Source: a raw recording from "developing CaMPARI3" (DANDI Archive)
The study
CaMPARI is a fluorescent calcium sensor that violet light converts permanently from green to red while calcium is high. It also dims reversibly on binding calcium, so its real-time signal has the opposite sign to GCaMP. The authors compared CaMPARI1 and candidate variants by two-photon imaging of living mouse visual cortex.

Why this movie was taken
It is one of many recordings for that comparison. Mouse phpV17-3 (P60) expresses variant 17 after retro-orbital injection of a PHP.N-capsid virus. It was imaged at 950 nm, about 100 µm deep, during visual stimulation of unstored type and timing. Left: fluorescence; active neurons should darken. Right: same area, dimming below each pixel's 85th percentile in noise units (1 black, 20 white). 150 frames, 0-59.6 s, each averaging 12 raw frames at 30 Hz, so faster events are blurred. A 172x172 px crop of 512x512, enlarged 2-fold and smoothed; crop and excerpt were placed using the authors' traces, so not a random sample. Scale not recorded. Motion and bleaching are uncorrected; noise, tissue movement, bleaching, stray light and vessel shadows can also appear on the right.

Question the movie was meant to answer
Does this variant's fluorescence change over time in living cortex during visual stimulation, and if so where and when?

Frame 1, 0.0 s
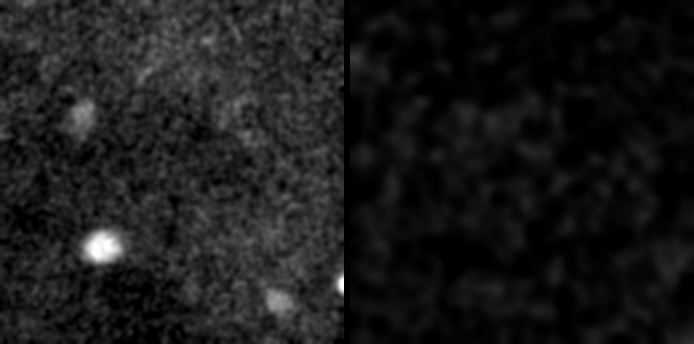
Neurons in the upper visual cortex of a living mouse, probably near the layer 1 to layer 2/3 border at this depth, are carrying CaMPARI variant 17 as a cytosolic calcium reporter. When such a neuron fires, voltage-gated channels admit calcium, which binds the sensor's calmodulin domain and dims its fluorescence; as pumps, exchangers and buffers clear the calcium, the sensor should brighten again. The recording asks whether visually driven input produces dimming here, and in which cells. Permanent photoconversion needs violet light, so only the reversible signal is at issue.

At the start, expression looks sparse or very uneven: one compact, intense cell body, part of another at the edge of the field, and two much fainter somata stand above diffuse neuropil, the felt of dendrites and axons, where a few thin streaks may be individual neurites. Capsid delivery through the blood commonly gives cells different gene doses, so the intense cell probably holds more sensor; its brightness alone cannot mean it is silent, nor that the faint cells are active. The dimming map is near zero, with weak mottling that does not outline any soma. The cells therefore sit close to their own bright reference level, consistent with low resting calcium and no detectable response yet.

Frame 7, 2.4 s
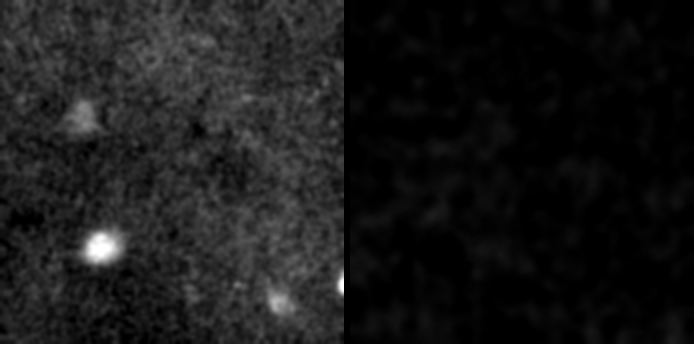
None of the visible neurons shows a calcium rise large or long enough to detect in these 2.4 s. The intense soma stays bright and dark in the dimming map, and no patch matching either faint soma appears. Brief firing with a small calcium load could still be lost in the averaging and noise.

The weak mottling fades across the whole neuropil, so the tissue moves slightly closer to its bright reference. A field-wide shift this small does not show that neurites are clearing calcium together. The upper faint soma gradually takes on a more triangular outline, while a small punctum emerges beside the lower one and a dark spot appears in the neuropil. Together these suggest that the brain moved slightly in depth, bringing a different slice of cells and processes into focus, rather than any cell changing shape.

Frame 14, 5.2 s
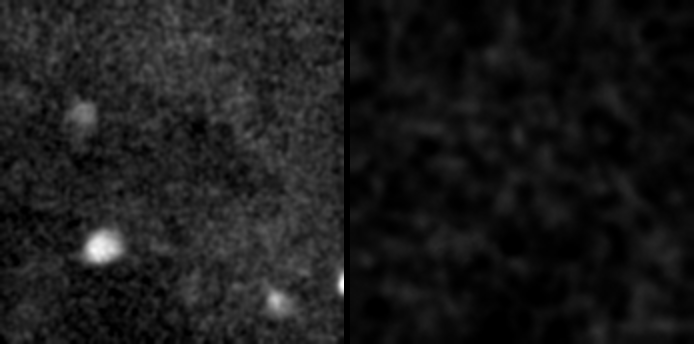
The neuropil has begun to dim together, and two cell bodies dim with it. The neuropil's map stays nearly black until about 4.0 s, then weak mottling strengthens through 5.2 s across most of the field as the neuropil loses about 4% of its brightness. A calcium rise in many dendrites and axons could do this, because visual input can drive diffuse neuropil activity as synapses and spikes open calcium channels, and calcium-bound CaMPARI is dimmer. In mouse visual cortex imaged with other calcium indicators, moving gratings reliably drive such neuropil responses (PMC5519560). The stimulus timing here is unknown.

The intense soma and the upper faint soma each lose about 8% from 4.0 to 5.2 s, roughly twice the neuropil's loss, so calcium may be rising in these two cells as well, though neither is yet conspicuous in the map. The lower soma loses only about 2%, which argues against a loss of light across the field. The neuropil's dark spot becomes less distinct because the tissue around it dims, not because the spot changes. The upper soma's rounder, smaller outline still leaves a focus shift possible; if calcium caused the onset, a return toward the bright reference should follow.

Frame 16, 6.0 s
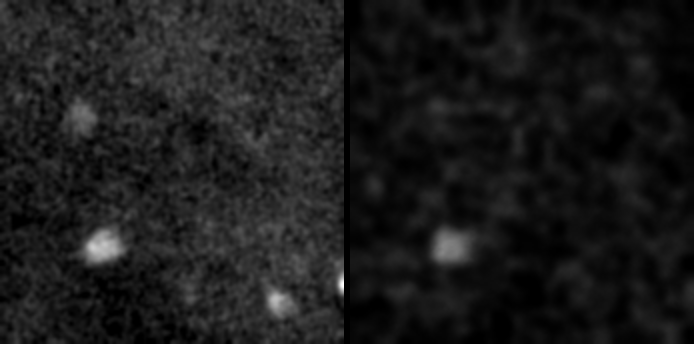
The intense neuron now shows the first conspicuous cell-specific dimming, best explained by a calcium rise in its soma. Its map signal is barely distinguishable from the neuropil at 5.2 s, appears weakly at 5.6 s and fills the cell body at 6.0 s, while the soma itself darkens in place to about 18% below its level at 3.6 s. The stepwise build-up suggests repeated spikes: each probably opens voltage-gated channels, and calcium enters faster than pumps and buffers remove it, so more sensor becomes calcium-bound. Slow sensor kinetics may also contribute.

Sideways movement would mainly mark the cell's edges, so it fits poorly. A focus shift could dim the whole soma, but the lower soma holds its brightness and the neuropil mottling barely grows. The upper faint soma has meanwhile settled about 9% below its level at 3.6 s, more than nearly all the neuropil around it. It may have a small calcium rise of its own, starting with the neuropil's, although its more diffuse outline leaves focus as an alternative. The lower soma shows no response. Whether the stimulus drove any of this remains unknown; recovery would strengthen the calcium reading.

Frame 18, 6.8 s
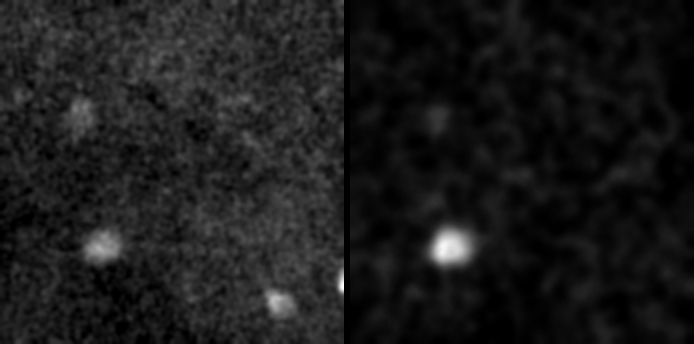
The intense neuron's somatic calcium is probably still rising, or the sensor is still catching up with an earlier rise. Its dimming map climbs from mid-grey at 6.0 s to near white at 6.8 s, with a smaller step in the second half, while the soma visibly loses brightness without moving. More than a second of build-up fits a train of spikes, with calcium entry outpacing extrusion, better than one brief spike. The slowing could mean that entry and removal are approaching balance, or that the sensor is nearing its limit.

The neuropil stops dimming and recovers very slightly while the soma goes on losing brightness, and the lower soma stays bright, so a field-wide loss of light or focus now explains this poorly. The earlier neuropil dimming was therefore not simply the start of this cell's response. The upper faint soma holds its reduced brightness and now shows as a weak patch against the fading mottle. A small, sustained calcium rise fits this, but its changing outline keeps a focus shift possible. No cell has recovered yet.

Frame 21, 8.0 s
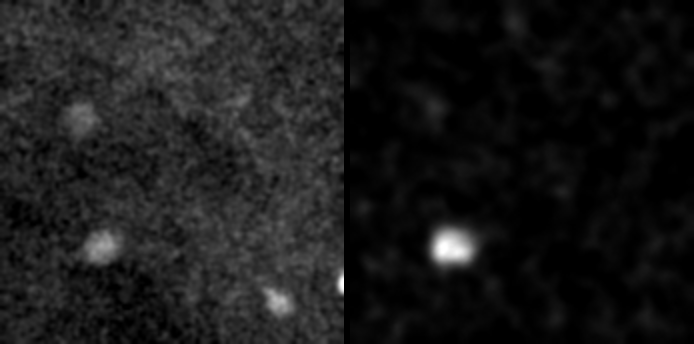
The intense neuron has stopped climbing and is holding its dimmed state, so its sensor is probably still largely calcium-bound. The soma stays in place at about 27% below its level before the response, and its dimming map gains only a little before levelling near white from about 7.2 s. This extends the slowing seen earlier into a plateau. Continued spiking could keep calcium entry matched to extrusion; alternatively, firing may already have ended while calcium leaves the sensor slowly. Sensor saturation could also flatten the signal, and parts of the soma reach the map's display limit, so a flat top does not prove constant calcium.

The neuropil meanwhile regains about half of what it lost, separating its time course from the soma's. The upper faint soma follows the neuropil rather than the intense cell: it is dimmest near 7.2 s, about 10% down, and begins to brighten by 8.0 s. Calcium clearance in neuropil and in this cell would explain both, and tissue settling back into focus remains an alternative. The intense neuron's own recovery has not begun.

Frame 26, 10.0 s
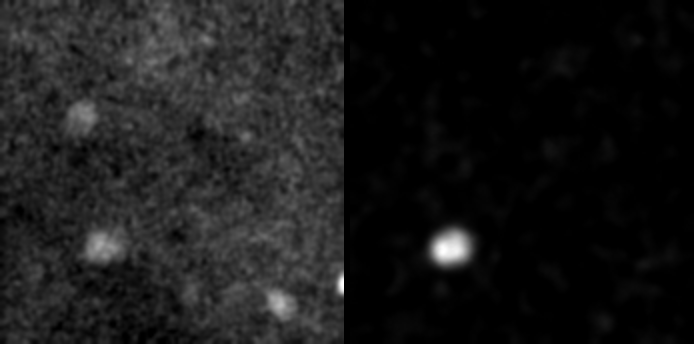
The intense neuron remains calcium-loaded four seconds after its response became clear, and its dimming deepens slightly. Its map signal is steady at 8.0-8.4 s, then turns solid white from 8.8 s to about 9.6 s as the soma grows a little duller, lowest at 9.2 s. The plateau noted at 8.0 s was therefore a pause rather than the peak. Further spikes probably added calcium before the earlier load was cleared, although slow sensor binding or a slight focus change could add a step this small. The white slips a little at 10.0 s, too little to call recovery.

The surrounding neuropil meanwhile darkens almost fully in the map, meaning it has returned to its bright reference. Bleaching or lost light across the field would not spare it, so the calcium reading gains support. The upper faint soma regains most of its lost brightness and its weak patch disappears, on the neuropil's schedule and seconds ahead of the intense cell. Its dip was therefore reversible, as a small calcium transient should be, though a focus shift that came and went would look the same. The lower soma shows no detectable response.

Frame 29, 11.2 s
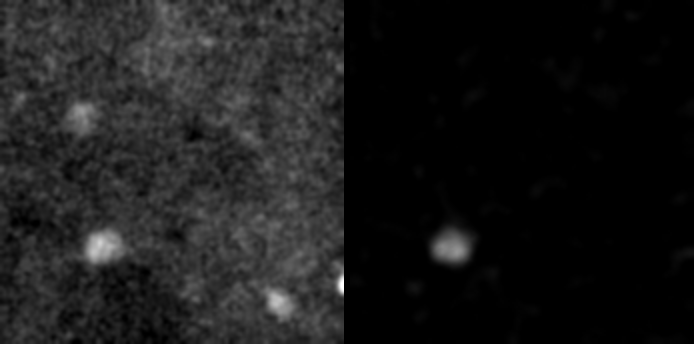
The intense neuron is now recovering: calcium is probably leaving its soma as spiking slows or stops, and the sensor brightens as its calmodulin domain releases calcium. Its dimming map falls in every frame from near white at 10.0 s to mid-grey at 11.2 s, while the soma regains brightness in place. The small slip at 10.0 s was therefore probably the start of recovery. Plasma-membrane pumps, sodium-calcium exchange and uptake into the ER would clear the calcium, but slow unbinding from the sensor may set the pace.

This reversal rules out bleaching as the main cause and strongly supports a calcium transient, since the neuropil stays near its reference and the faint somata show no matching change. Recovery is still incomplete. The residual signal narrows toward a very faint streak above the soma, perhaps a proximal dendrite, though it barely exceeds the noise and a slight shift could produce it.

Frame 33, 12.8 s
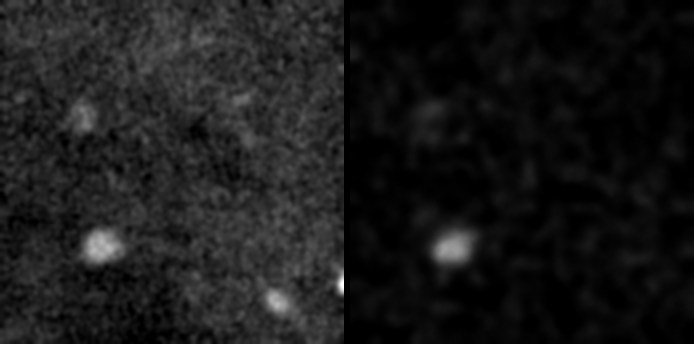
The intense neuron's recovery stalls well short of its bright reference and then reverses, so its calcium is probably rising again from a residual load. Its dimming map eases only slightly to about 12.0 s, far more slowly than between 10.0 and 11.2 s, then strengthens by 12.8 s as the soma loses about 4% of its brightness. Residual firing could have balanced extrusion during the stall, or calcium may leave the cell and sensor in a fast phase followed by a slow one; new spikes would explain the rise.

The rise is not specific to this cell. The neuropil starts dimming across the field at about 12.0 s, 8 s after its first onset, and the upper faint soma dims with it by about 7%, roughly twice as much. A recording from another mouse, also starting at its first frame, shows a neuropil dip at this same time. Random tissue movement is therefore an unlikely cause, and shared activity or another effect tied to the experiment fits better. The intense soma's signal does skew toward one edge, so a small shift may distort it. A large second response is not yet established.

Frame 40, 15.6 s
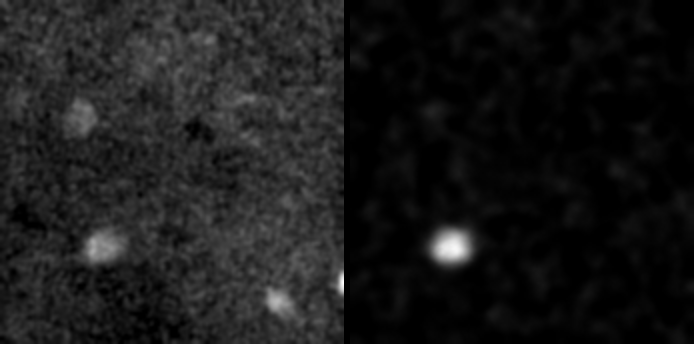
The intense neuron is having a second calcium rise before recovering from the first, probably because renewed spiking adds calcium to what remains. Its dimming map strengthens slowly to 13.6 s, then reaches near white by 15.2-15.6 s, while the soma darkens again to about 26% below its level before the first response. This build-up takes over three seconds from its start at 12.0 s, more gradual than the first, suggesting sustained or gathering firing rather than one brief burst. A returning response also shows that the sensor remains able to report calcium after its first episode.

The neuropil mottling and the upper faint soma's patch are strongest near 13.2 s and then fade while this soma keeps dimming, and the lower soma holds its brightness. The signal also loses its one-sided skew and fills the cell body, so movement cannot explain the rise. As in the first episode, neuropil and upper soma dip early and recover, while the intense cell outlasts them. Both episodes begin with a neuropil dip, 8 s apart, which makes repeated visual input more likely, but spontaneous firing remains possible without stimulus times.

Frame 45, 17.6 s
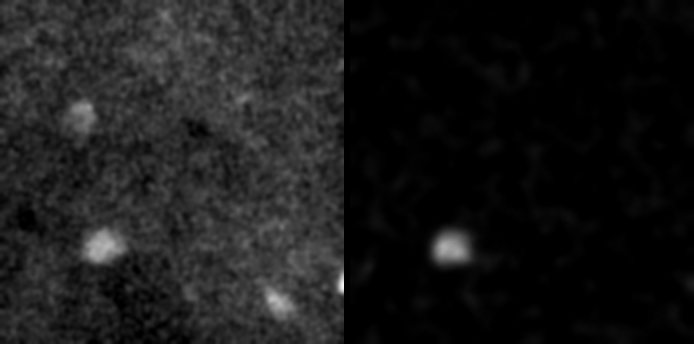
The intense neuron's second calcium rise has peaked and is now subsiding, probably because spiking has slackened enough for extrusion to outpace entry. Its dimming map is strongest at 15.6 s, then falls steadily to a lighter mid-grey by 17.6 s, while the soma brightens in place. Unlike the first response, this one shows no clear plateau.

The decline is gentler than the first: the soma regains brightness at less than half the rate seen between 10.0 and 11.2 s. The same sensor in the same cell can therefore recover faster than this, so slow unbinding alone is unlikely to set the present pace. Firing that tapers off, still admitting some calcium, is a better guess, though calcium accumulated over two episodes might also slow clearance.

The neuropil remains near its reference. The upper faint soma finishes recovering from its own dip and the lower soma shows no matching signal, so this decline belongs to the intense cell. The upper soma's lopsided outline suggests that slight focus changes could modestly distort the decay.

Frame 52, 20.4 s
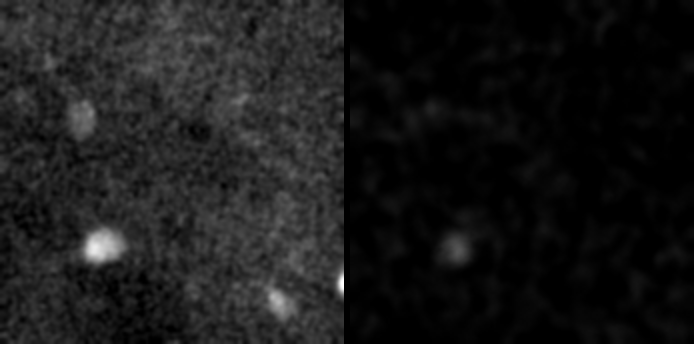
The intense neuron has cleared most of the calcium from its second episode, probably because its firing has now largely stopped. Its recovery pauses between about 18.0 and 19.0 s, with the dimming map hardly changing, then the map drops clearly to a dark grey by 20.0 s while the soma regains brightness in place. Extrusion and sensor unbinding alone should be fastest at the start, so this late acceleration suggests that spikes kept admitting calcium until about 19 s. It supports tapering firing over clearance slowed by accumulated calcium, although slight focus drift could distort the curve.

The cell now sits closer to its bright reference than during the stall around 12 s. That residual was therefore reversible, as expected for calcium-bound sensor, rather than permanent loss by bleaching. At 20.4 s the fall levels off as the neuropil begins dimming for a third time, again about 8 s after the last onset, and the upper faint soma dims with it. The levelling may therefore be the start of another shared rise rather than the end of clearance.

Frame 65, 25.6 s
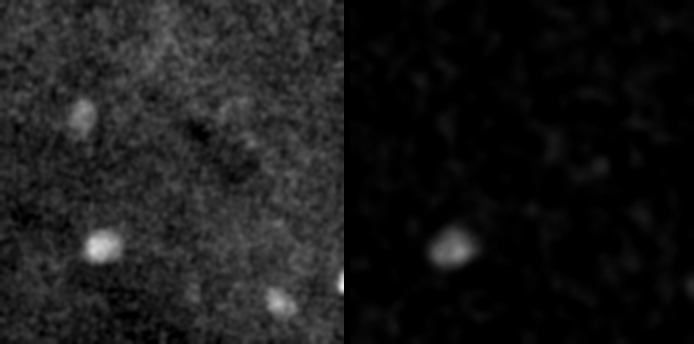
The intense neuron has not returned to rest: its calcium probably stays above baseline, with small bouts of spikes adding to what extrusion removes. Its dimming map strengthens from dark grey at 20.4 s to mid-grey at 22.4 s, eases by 24.0 s, then climbs again to its highest level of this interval at 25.6 s, still well below either earlier peak. The first small rise starts alongside the third neuropil dip, near 20 s, but outlasts it, so a field-wide change cannot explain all of it.

The upper faint soma also dips with the neuropil, losing about 6% to 21.4 s before recovering by 23.2 s, as it did near 6 and 13 s. Three dips of a cell body, each larger than the neuropil's, make a small repeated calcium response plausible. The lower soma shows no clear response.

The last rise, from 24.4 s, fills the intense cell body while the neuropil stays mostly near its reference. It may be the start of a third calcium episode. Focus drift still competes: the neuropil's dark spot lengthens into an oblique band, perhaps a vessel or its shadow, and the soma at the field edge gains a trace of signal. Continued build-up would favour calcium.

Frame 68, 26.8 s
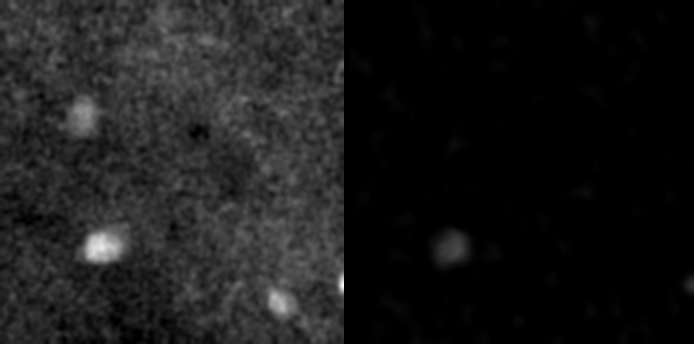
The intense neuron's small calcium rise has ended without becoming a third full episode, so the build-up suggested at 25.6 s did not follow. Its dimming map holds at mid-grey to 26.0 s, then falls in two steps to dark grey by 26.8 s as the soma brightens. A few spikes may have added a modest load that pumps and exchangers cleared within about a second. Such a small load would fit a decline that starts sooner than after either large response.

Movement probably contributes to this fall. The soma gains a faint extension on one side, where the map loses its signal first, and the neuropil's dark band shrinks back to a spot, as if a slightly different plane were in view. The neuropil also moves closer to its bright reference. Calcium clearance and refocusing therefore cannot be separated here. Neither faint soma responds, and the edge soma's weak trace persists, too slight and too close to the border to interpret.

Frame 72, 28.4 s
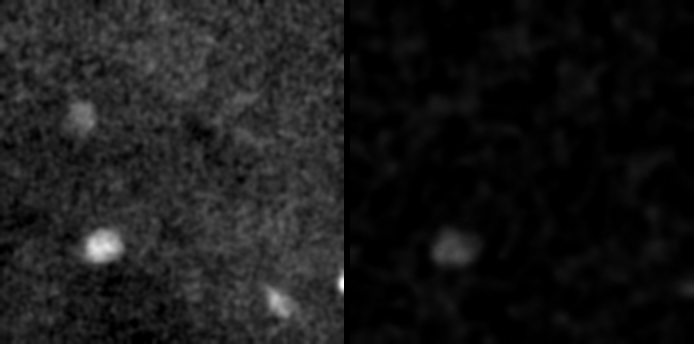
The intense neuron nearly finishes clearing its small calcium load, then dims again as the whole neuropil does. Its map falls to a very dark grey by 27.6 s, probably as extrusion continues with little firing, then strengthens through 28.4 s as mottling spreads across the field. The soma loses about 5% in those 0.8 s, twice the neuropil's loss, so a calcium rise in this cell may be adding to a shared one. The upper faint soma dims too. Focus also changes slightly: the lower soma narrows to a wedge and the intense soma loses its side extension.

The neuropil's dimming keeps a rhythm, starting near 4, 12, 20 and now 28 s, and the intense neuron begins to dim within about half a second of each. Another mouse's recording in this set has neuropil dips at the same times, so the beat belongs to the experiment rather than to this animal's movement. An 8 s cycle is also what 4 s gratings with 4 s of grey would give, one of the schedules used in published CaMPARI recordings (PMC9871923). Leaked display light is a weaker candidate, since bright neuropil loses more than dark areas do; blood-flow changes or a body movement triggered by the stimulus remain possible. Another onset near 36 s would be expected.

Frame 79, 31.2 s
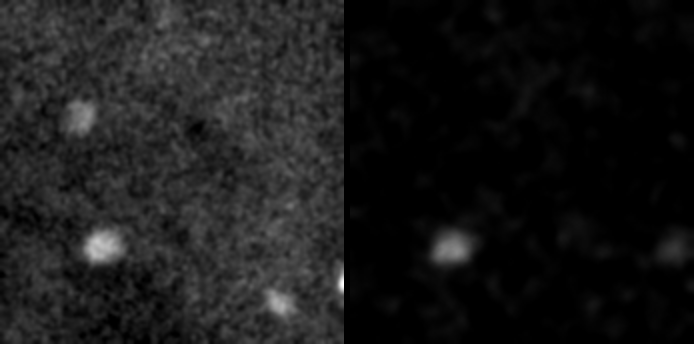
The intense neuron is entering a third, slower calcium rise, probably because renewed spiking admits calcium slightly faster than it is cleared. Its dimming map climbs from dark grey at 28.4 s to a lighter mid-grey by 31.2 s, while the soma dulls in place. This is still well below the first two peaks, suggesting weaker or sparser firing. The neuropil mottling persists to about 29.6 s, then fades while the soma keeps dimming, and the upper faint soma recovers along with the neuropil, so shared light loss cannot explain the whole rise. From about 29.6 to 30.8 s a faint arm of dimming extends obliquely from the soma. It may be calcium in a proximal dendrite, but it barely exceeds the mottle.

From 30.4 s a second, soma-sized dimming patch appears near the field edge. It lies in neuropil beside the bright edge soma, not on it, and no distinct cell is visible there. A weakly expressing or slightly out-of-focus neuron may be taking up calcium, but a process leaving focus or a vessel shadow could also produce it.

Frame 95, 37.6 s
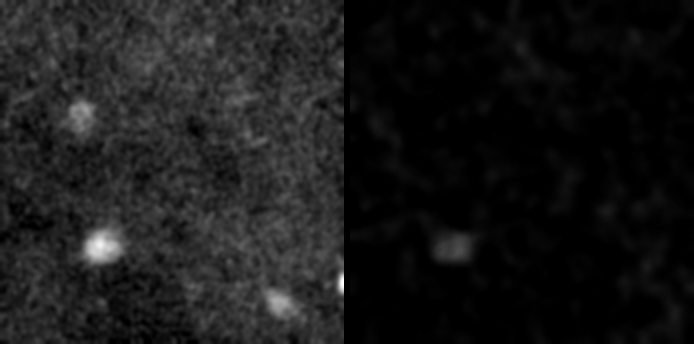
The intense neuron's third calcium rise stays modest, renews itself once and then subsides, probably because sparse firing adds only small loads that are cleared between bouts. Its dimming map eases from 31.2 to 33.2 s, rebounds to slightly beyond its earlier level by 34.4 s, then falls to dark grey by 37.6 s as the soma brightens in place. Weak neuropil mottling accompanies the rebound, so movement or shared light loss may add to it, but the soma's signal is far stronger and remains at 35.6 s after the mottling clears.

The soma-sized patch near the field edge fades by 32.4 s and is gone by 33.2 s. Such a brief, reversible signal fits a small calcium transient in a dim neuron, but also a structure slipping in and out of focus.

The neuropil dims again from about 36 s, on the predicted beat but by only 1-2%, less than in the first four cycles. The neuron recovers rather than rises at this onset, and its bout at 34.4 s falls between beats. The shared drive is thus not followed every time, as expected if this neuron prefers some stimuli or also fires spontaneously.

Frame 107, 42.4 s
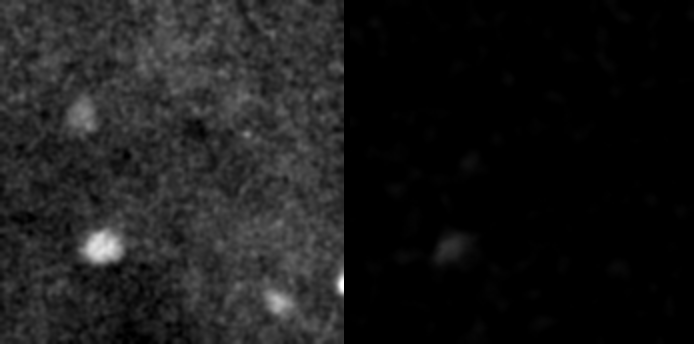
The intense neuron moves closer to rest and then has a small, brief dip, probably because firing has become sparse and one short bout adds a little calcium. Its dimming map fades from dark grey at 37.6 s to barely visible at 40.0-40.4 s, while the soma brightens in place. Pumps and exchangers are presumably removing much of the remaining load, with slow release from the sensor perhaps stretching the tail. Recovery is not complete, since the soma is still about 7% below its level before the first response, but it is close enough to rule out much bleaching.

From 40.4 to 41.6 s the soma loses about 5% and its map signal returns, then most of that loss is recovered by 42.4 s. The neuropil brightens slightly over the same second and no faint soma follows, so shared light loss cannot be the cause, and a few spikes are a reasonable guess. Focus is shifting too, since the neuropil's dark spot is sharpest around 40.0-40.8 s and then blurs and the patch over the soma is uneven, so a small calcium response is likely rather than certain.

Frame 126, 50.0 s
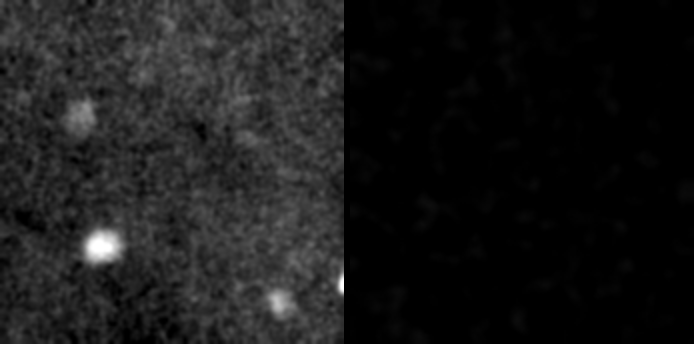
The intense neuron has another small calcium rise and then falls quiet, probably because a short bout of spikes adds a load that is soon cleared. Its dimming map starts from a dark grey at 42.4-42.8 s, where the preceding small dip had mostly recovered, strengthens to mid-grey at 44.0 s, weakens by 44.8 s and is gone by 46.4 s, as the soma dulls and then brightens in place. This rise is therefore separate from the smaller one at 41.6 s. Its final recovery is faster than the first large one, so the sensor can release calcium within a second or two; the slower recoveries earlier were probably stretched by continued firing.

The neuropil dims by under 1% near 44.8 s, too little to support the 8 s rhythm by itself, and the soma's rise starts before the beat.

From 46.4 s the soma shows no detectable dimming, is brightest at 48.0 s and dulls by about 2% by 50.0 s. Calcium is probably at rest, with sensor unbinding complete or nearly so, although the map cannot show levels above its reference. Such full recovery argues against substantial bleaching. Neither faint soma responds.

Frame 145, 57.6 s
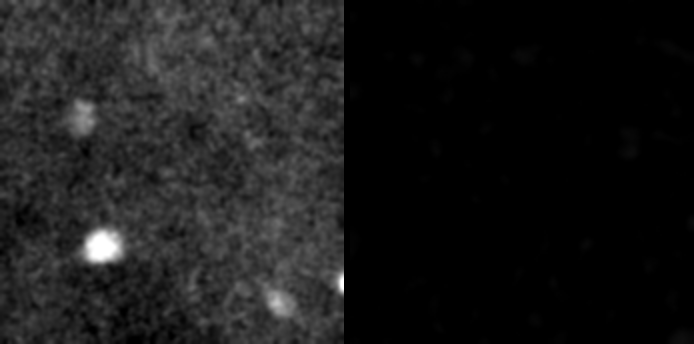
The intense neuron stays near rest with no further clear calcium episode, so it has probably become quiet or fires too sparsely to build up calcium. Its core dulls slightly at 50.8 and 52.4 s, then regains brightness and is brightest at about 57.6 s, while the dimming map shows at most a trace over it at 52.4 s. A small calcium load is possible. But the soma widens slightly at the same time, and the neuropil's dark spot sharpens and then fades by 57.6 s, so a focus shift explains the dip equally well.

The late brightening further argues against substantial bleaching. It carries the soma about 4-6% above its first level, and the neuropil has brightened by a similar fraction over the minute, so much of it is probably a slow field-wide change rather than the last calcium leaving the sensor.

The neuropil's dips have shrunk from about 4% to almost nothing, with only a barely visible one near 52.4 s. The other mouse's recording still dips strongly near this time, so the beat itself probably continues while this patch of cortex responds less, perhaps through adaptation or because it prefers other stimuli. Neither faint soma responds, although their outlines keep shifting.

